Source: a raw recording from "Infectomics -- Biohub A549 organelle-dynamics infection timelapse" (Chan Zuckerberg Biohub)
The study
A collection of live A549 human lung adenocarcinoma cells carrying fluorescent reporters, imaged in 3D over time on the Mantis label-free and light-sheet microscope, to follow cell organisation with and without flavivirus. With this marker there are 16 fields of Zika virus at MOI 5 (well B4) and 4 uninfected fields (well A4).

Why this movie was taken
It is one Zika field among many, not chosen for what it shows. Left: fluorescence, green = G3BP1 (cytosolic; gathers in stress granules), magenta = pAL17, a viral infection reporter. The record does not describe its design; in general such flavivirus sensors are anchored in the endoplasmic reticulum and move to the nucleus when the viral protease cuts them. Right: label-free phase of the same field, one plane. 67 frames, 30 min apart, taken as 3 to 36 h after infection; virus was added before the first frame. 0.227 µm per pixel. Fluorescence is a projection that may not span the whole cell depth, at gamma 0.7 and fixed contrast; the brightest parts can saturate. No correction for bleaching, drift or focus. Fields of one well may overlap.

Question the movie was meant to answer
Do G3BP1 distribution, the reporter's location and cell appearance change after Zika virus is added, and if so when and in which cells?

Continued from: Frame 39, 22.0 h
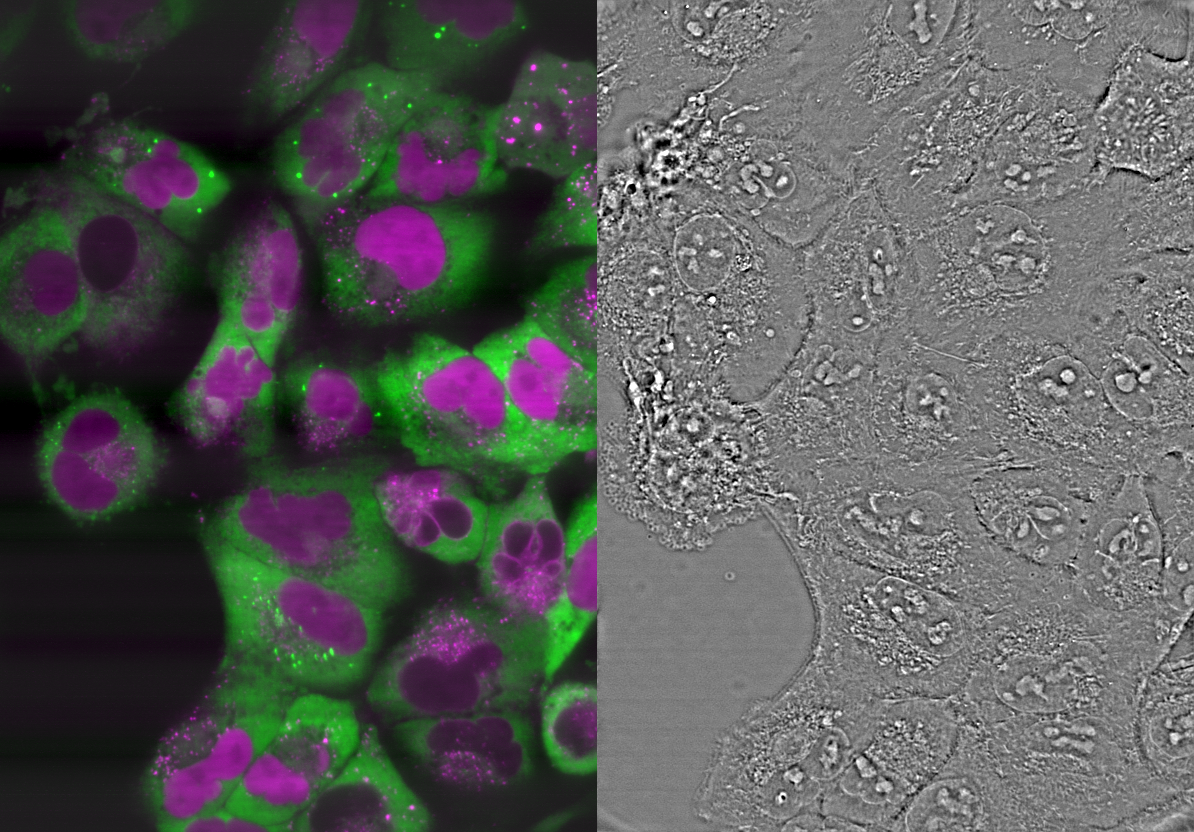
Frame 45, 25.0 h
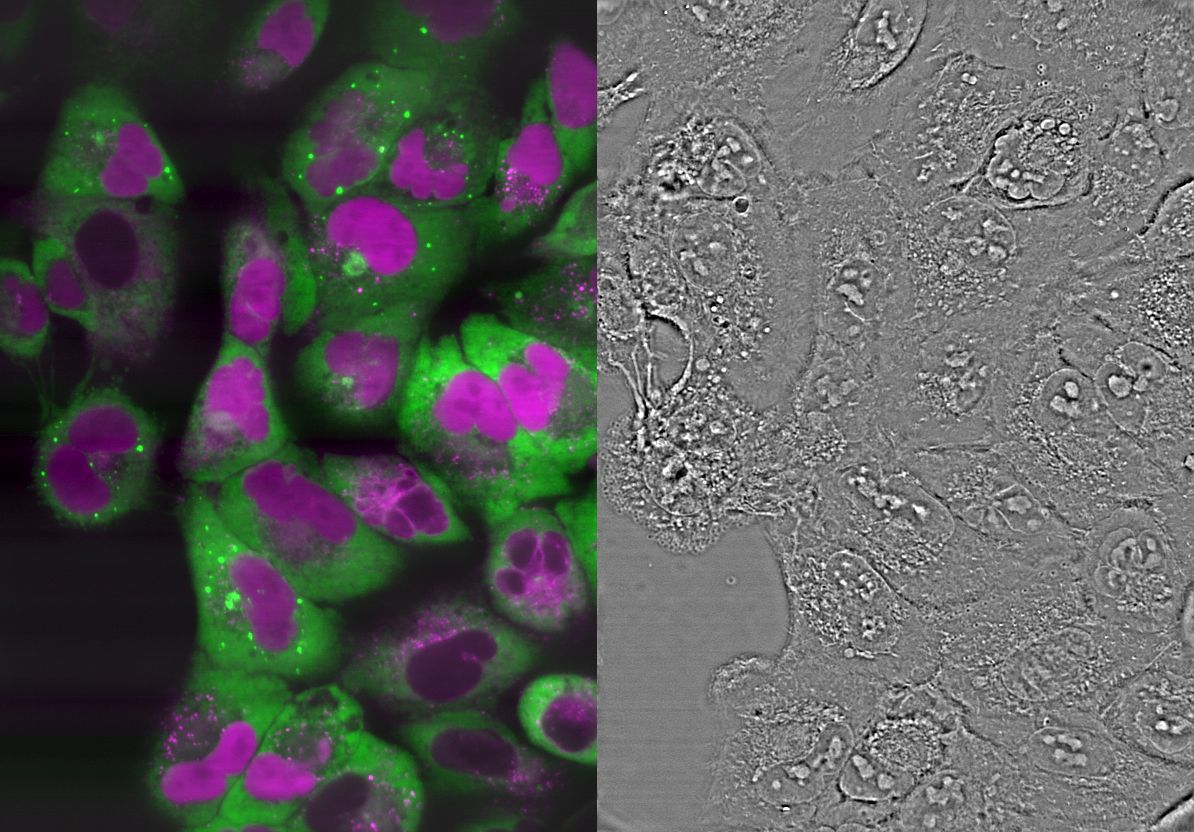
Two A549 cells now develop the most infection-like change of form so far. In the cell beside the upper G3BP1-puncta cell, and in one at the lower free edge, refractile vacuoles ring the rounded G3BP1-poor zone that had gathered beside each nucleus. They emerge around 24.0 h and are obvious by 25.0 h, while both nuclei have filled with pAL17, the upper one gaining about another third since 22.0 h. In other work Zika reorganises ER into a compact viroplasm beside the nucleus (PMC8699624) and swells ER into vacuoles that precede a paraptosis-like death (PMC6971992). Two uninfected fields show no such vacuoles, so infection is the likely cause.

G3BP1 also condenses beside nuclei. In the cell next to the dead cell's remains, one large G3BP1 body grows from 22.5 h, peaks at 23.5 h and is nearly gone by 25.0 h. A ring-like body grows in the large-nucleus cell from 24.0 h, and a smaller cluster forms in the cell below it. G3BP1 joins double-stranded RNA at Zika replication sites in Huh7 cells (PMC6613768), so recruitment to such a site is possible, as is an ordinary merging granule.

The upper-right cell completes mitosis, leaving two daughters with pAL17-filled nuclei by 23.5 h. The left-hand cell of the dark-nucleus pair also divides: it rounds by 22.5 h, forms a plate by 23.0 h and has two small daughters by 24.0 h.

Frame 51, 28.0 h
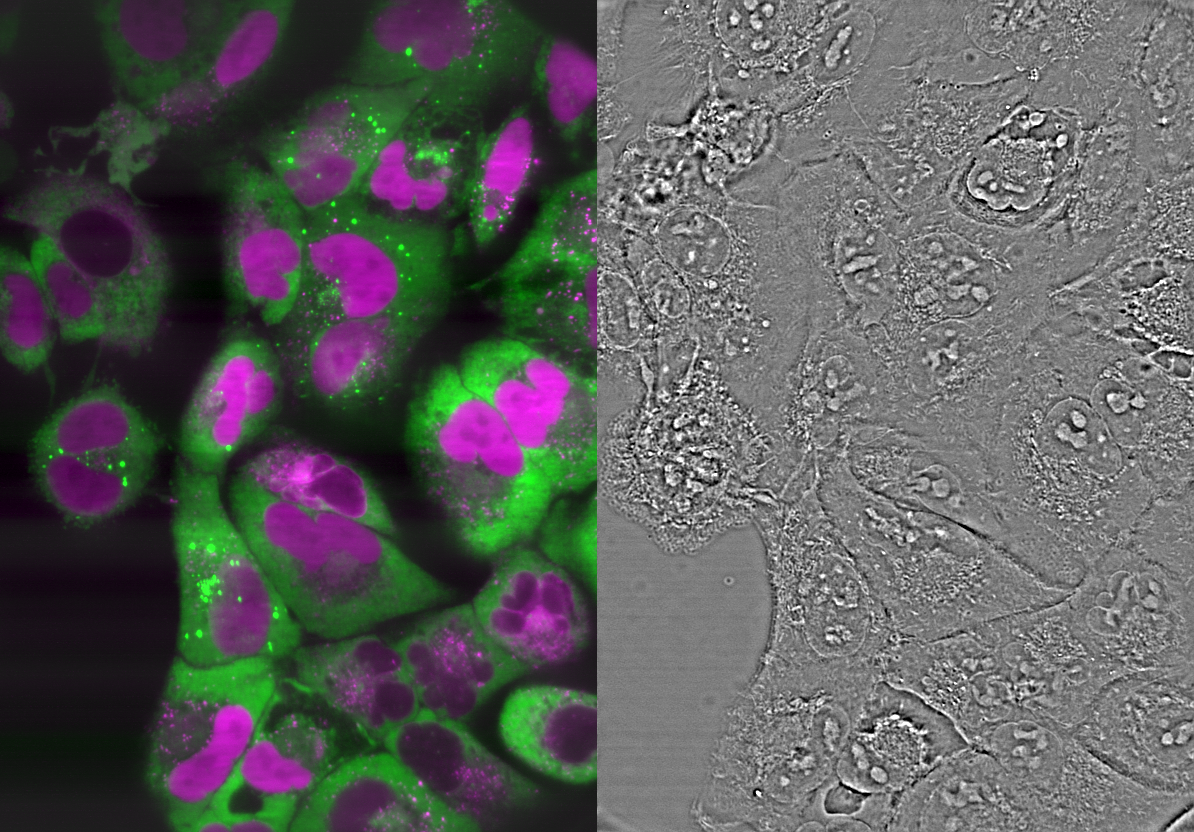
Infection-like damage now advances in some A549 cells while others still divide. The two vacuolated cells keep their refractile rings, and by 28.0 h their nuclei are squeezed into curved or wedge-like shapes around the rounded perinuclear zone. In the upper one, G3BP1 gathers in that zone, which had held little before; in the lower one it stays G3BP1-poor. A third cell, at the right edge, starts forming vacuoles by 26.5 h and is full of them by 28.0 h. An expanding, ER-derived replication zone would explain the pattern.

The G3BP1-puncta cell above the dark-nucleus cell dies quickly: it is intact at 25.5 h, blebbing at 26.0 h, and shrunken with its nuclear pAL17 lost by 26.5 h. This looks like apoptosis, in a cell whose nucleus had filled hours earlier and which formed no large vacuoles, so virus-induced death is plausible.

Near the bottom of the sheet, the dark-nucleus cell with refractile granules rounds up at 25.5 h and forms two daughters by 26.5 h, whose lobed nuclei stay dark, without evidence of cleavage. The left of the two lobed daughters born at 18.5 h, dark until now, begins to gain nuclear pAL17 by 28.0 h.

In the large-nucleus cell, the G3BP1 ring loosens into a granular patch in the nucleus's hollow, with puncta scattered around it. The spindle cell's puncta persist.

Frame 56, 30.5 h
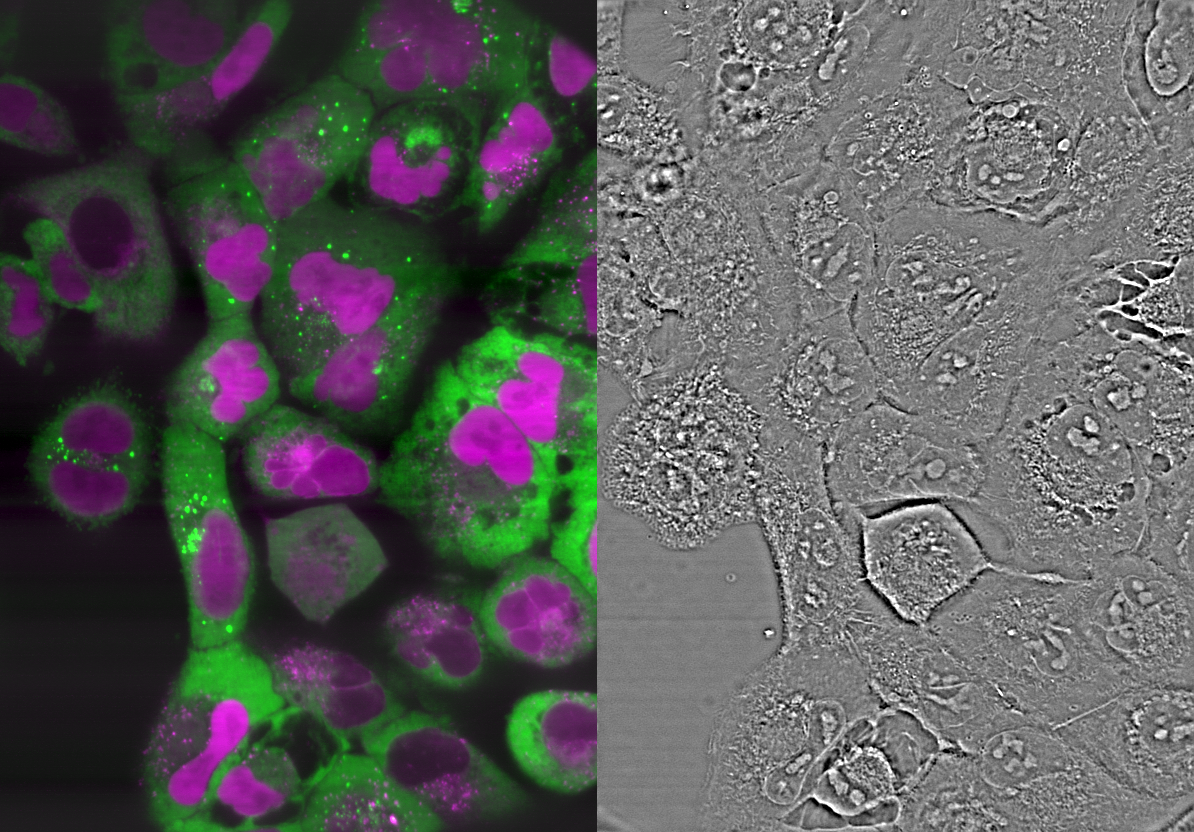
Infection-like vacuolation now reaches the strongly G3BP1-positive pair. By 29.5 h refractile vacuoles begin to ring a G3BP1-poor zone beside the left nucleus, and by 30.5 h they are prominent and leave G3BP1-excluding holes. That zone was visible hours before, so the vacuoles follow it. Repetition of this order favours a viral replication zone with swelling ER around it. The lower vacuolated cell's cavities enlarge, while the upper one's become less conspicuous around its persistent G3BP1 clump.

The two lobed daughters born at 18.5 h, long dark inside, now switch: their nuclear pAL17 rises by about half between 28.0 and 30.5 h, in interphase, until the interior matches the bright lines between lobes. This is one of the best-timed signs of cleavage here, and it comes many hours after the first cells.

The large nucleus loses most of its pAL17 at 30.0 h while the cytoplasm gains a diffuse signal; by 30.5 h it has refilled, whereas the neighbouring cell just below keeps its own signal. With no rounding or division, this probably reflects brief envelope rupture, repair and reimport, so nuclear pAL17 can change without new cleavage.

The long-nucleus cell below the lobed daughter retracts, rounds and loses its nuclear boundary by 30.5 h, probably entering mitosis with an already filled nucleus. The spindle cell's G3BP1 puncta persist.

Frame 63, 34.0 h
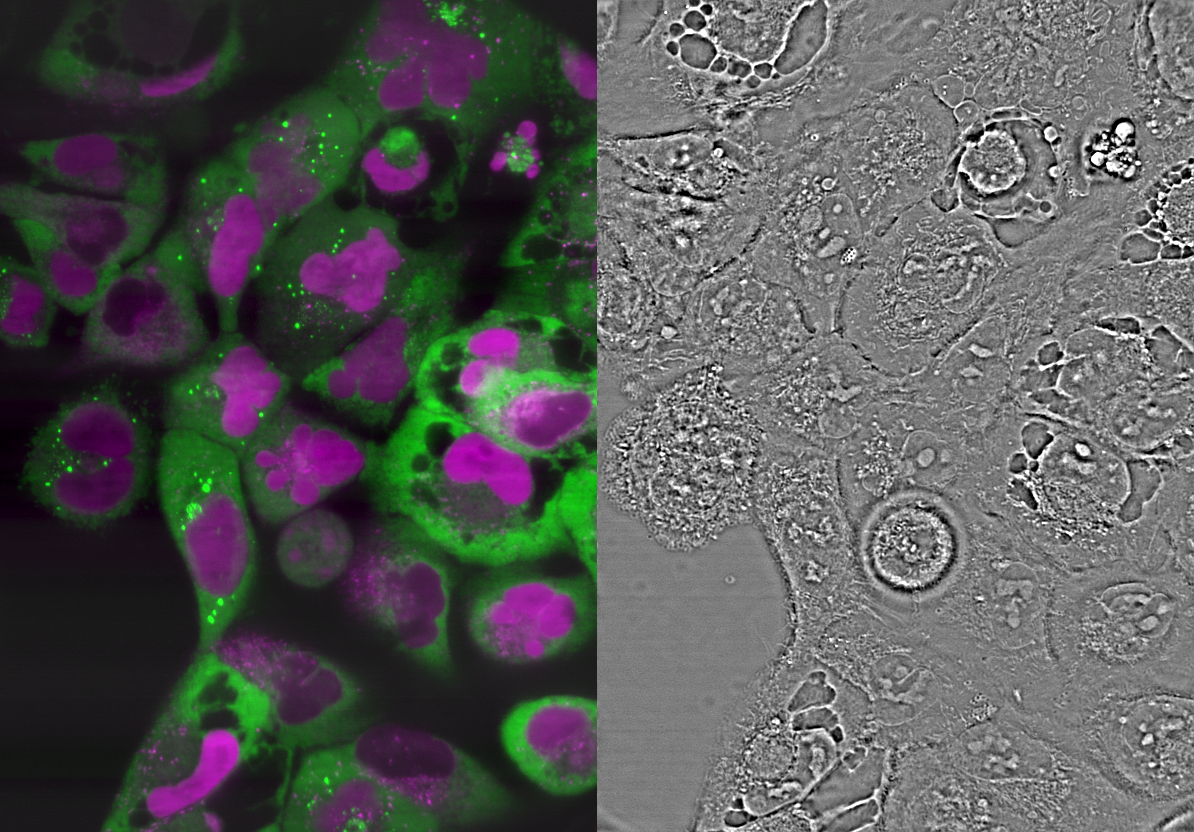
Vacuolation becomes the dominant change in this part of the A549 sheet. Both cells of the strongly G3BP1-positive pair, the lower free-edge cell and a cell at the upper margin now carry large cavities around a central zone. The upper-margin cell's own nucleus stays rounded and comparatively dim, while a neighbour's pAL17-filled nucleus is pressed into a crescent against it, so the swelling also deforms adjacent cells. From 31.0 h a pAL17-rich cell pushes in between the pair.

The cell beside the upper vacuolated one is intact at 32.5 h and a cluster of blebs by 33.0 h, probably apoptotic. It was a pAL17-filled daughter of the upper-right division and showed no obvious vacuolation first.

Nuclear filling reaches late cells: the two lobed daughters brighten further, and the strongly G3BP1-positive teardrop cell, dark until about 29 h, gains about half again between 30.5 and 34.0 h.

The large nucleus again empties its pAL17 into the cytoplasm at 33.0 h and largely refills by 34.0 h, supporting repeated envelope rupture and repair.

The remaining dark-nucleus cell divides by 31.5 h and its daughters respread by 32.0 h. The rounded long-nucleus cell instead stays round and undivided, which suggests mitotic delay, though early death is possible; in neural progenitors, Zika raises the frequency of abnormal mitoses (PMC5180086).

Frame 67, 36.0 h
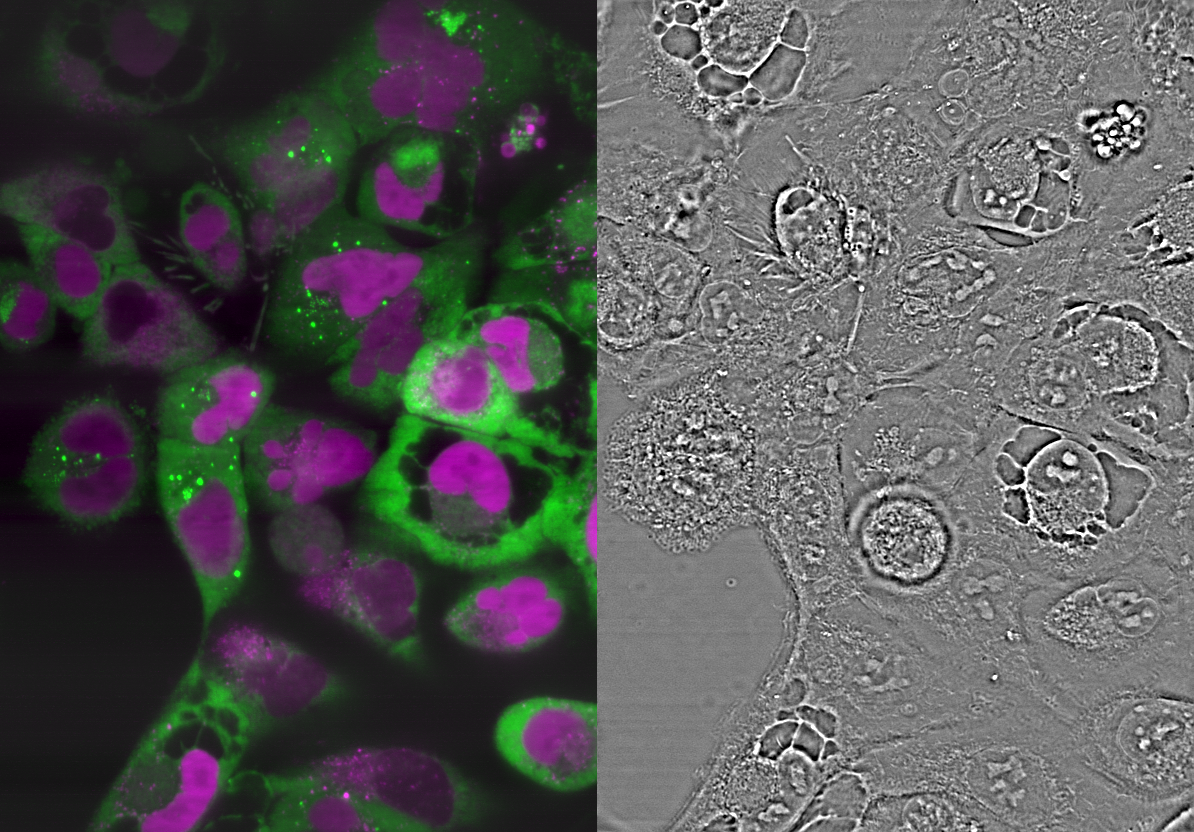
The cell with the upright elongated nucleus, left of the large-nucleus cell, dies within about an hour. At 34.5 h it tears free of its lower contacts and contracts; by 35.0 h its diffuse G3BP1 is largely gone, leaving a shrunken, dimming nucleus. Rapid loss of cytosolic protein suggests membrane rupture, though apoptosis may have come first. It carried G3BP1 puncta and a pAL17-filled nucleus but no large vacuoles, so Zika probably contributed without the vacuolating route. Its left neighbour also contracts and moves into the vacated area by 36.0 h, leaving G3BP1-containing retraction fibres.

In the strongly G3BP1-positive pair, a rounded, G3BP1-poor zone fills each nucleus's concave side, bordered by vacuoles. A zone that excludes cytosol fits packed viral replication membranes. The upper vacuolated cell instead concentrates G3BP1 there, and its cavities become conspicuous again, so vacuolation fluctuates.

The round cell has neither divided nor respread in the 5.5 h since it drew in, whereas earlier mitoses here took roughly an hour. It loses about a third of its G3BP1 signal after 33 h, favouring failed mitosis or death.

The teardrop cell's nucleus keeps filling with pAL17 to the end, so cleavage is still reaching new cells at 36.0 h while early ones are already vacuolated. The spindle cell's puncta persist.

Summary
Zika virus replicates on ER membranes, where its protease may also release pAL17 to the nucleus. G3BP1 condenses when translation stalls. From 3 to about 11 h the A549 cells behaved normally: they crawled, reshaped lobed nuclei and divided, with G3BP1 diffuse and pAL17 mainly in perinuclear puncta.

Nuclear pAL17 then rose cell by cell: from 11 to 12 h in the bright pair and the large-nucleus cell, from about 14 to 18 h in many neighbours, and from 28 to 30 h in the last daughters and the teardrop cell. G3BP1 puncta appeared at 16 h and persisted in a minority. From about 16 h a rounded, G3BP1-poor zone gathered beside some nuclei and bent them, and from about 24 h refractile vacuoles ringed it. This matches the compact Zika viroplasm described by others (PMC8699624) and ER-derived vacuolation (PMC6971992). Several cells died between 20 and 35 h, yet others still divided up to 31.5 h.

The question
Yes: all three features change after virus is added, at different times in different cells. Nuclei clearly brighter than their cytoplasm rise from about 6% at 11 h to 21% at 14 h, 53% at 18 h and 75% at 36 h. In two uninfected fields almost none reach that level at any time and nuclear pAL17 slowly fades, so bleaching or reporter accumulation does not explain the rise. Fading of pAL17 puncta is not informative, because it happens without virus too. The original dark-nucleus cells never filled: one stayed dark for 28 h until it divided.

Persistent G3BP1 puncta and large vacuoles were also not seen in the uninfected fields. Puncta came after or with nuclear filling in the cells followed. Vacuoles followed filling by roughly 10 to 18 h in the cells that could be traced, and not every filled cell became vacuolated. The order of nuclear filling, perinuclear zone and vacuoles supports infection strongly, but no viral antigen was stained, and one Zika field cannot give the infected fraction.

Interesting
First, the perinuclear zone changes its G3BP1 content. It stays G3BP1-poor in the bright pair and the lower free-edge cell, but in the upper cell it starts poor and fills with G3BP1 around 28 h, and the large-nucleus cell formed a G3BP1 ring there at 24 h. In Huh7 cells G3BP1 joins double-stranded RNA at Zika replication sites (PMC6613768). Whether these are stages of one process is a guess; staining the same cells for double-stranded RNA, NS3 and ER, with electron microscopy, would test it.

Second, the large nucleus lost its pAL17 into the cytoplasm at 30.0 and 33.0 h, then refilled within 0.5 to 1 h without dividing. Repeated envelope rupture and repair is likely, perhaps as the nucleus is bent. An independent nuclear-import reporter and a rupture sensor such as cGAS or BAF would show whether infection raises its frequency.

Third, mitosis may fail in infected cells. Dark-nucleus cells divided promptly at 26 and 31.5 h, whereas the long-nucleus cell, already filled with pAL17, rounded at 30.5 h and stayed undivided for 5.5 h. One filled cell did divide at 23 h, so this is only a lead; scoring mitoses by nuclear pAL17 across all 16 infected and 4 control fields would test it.

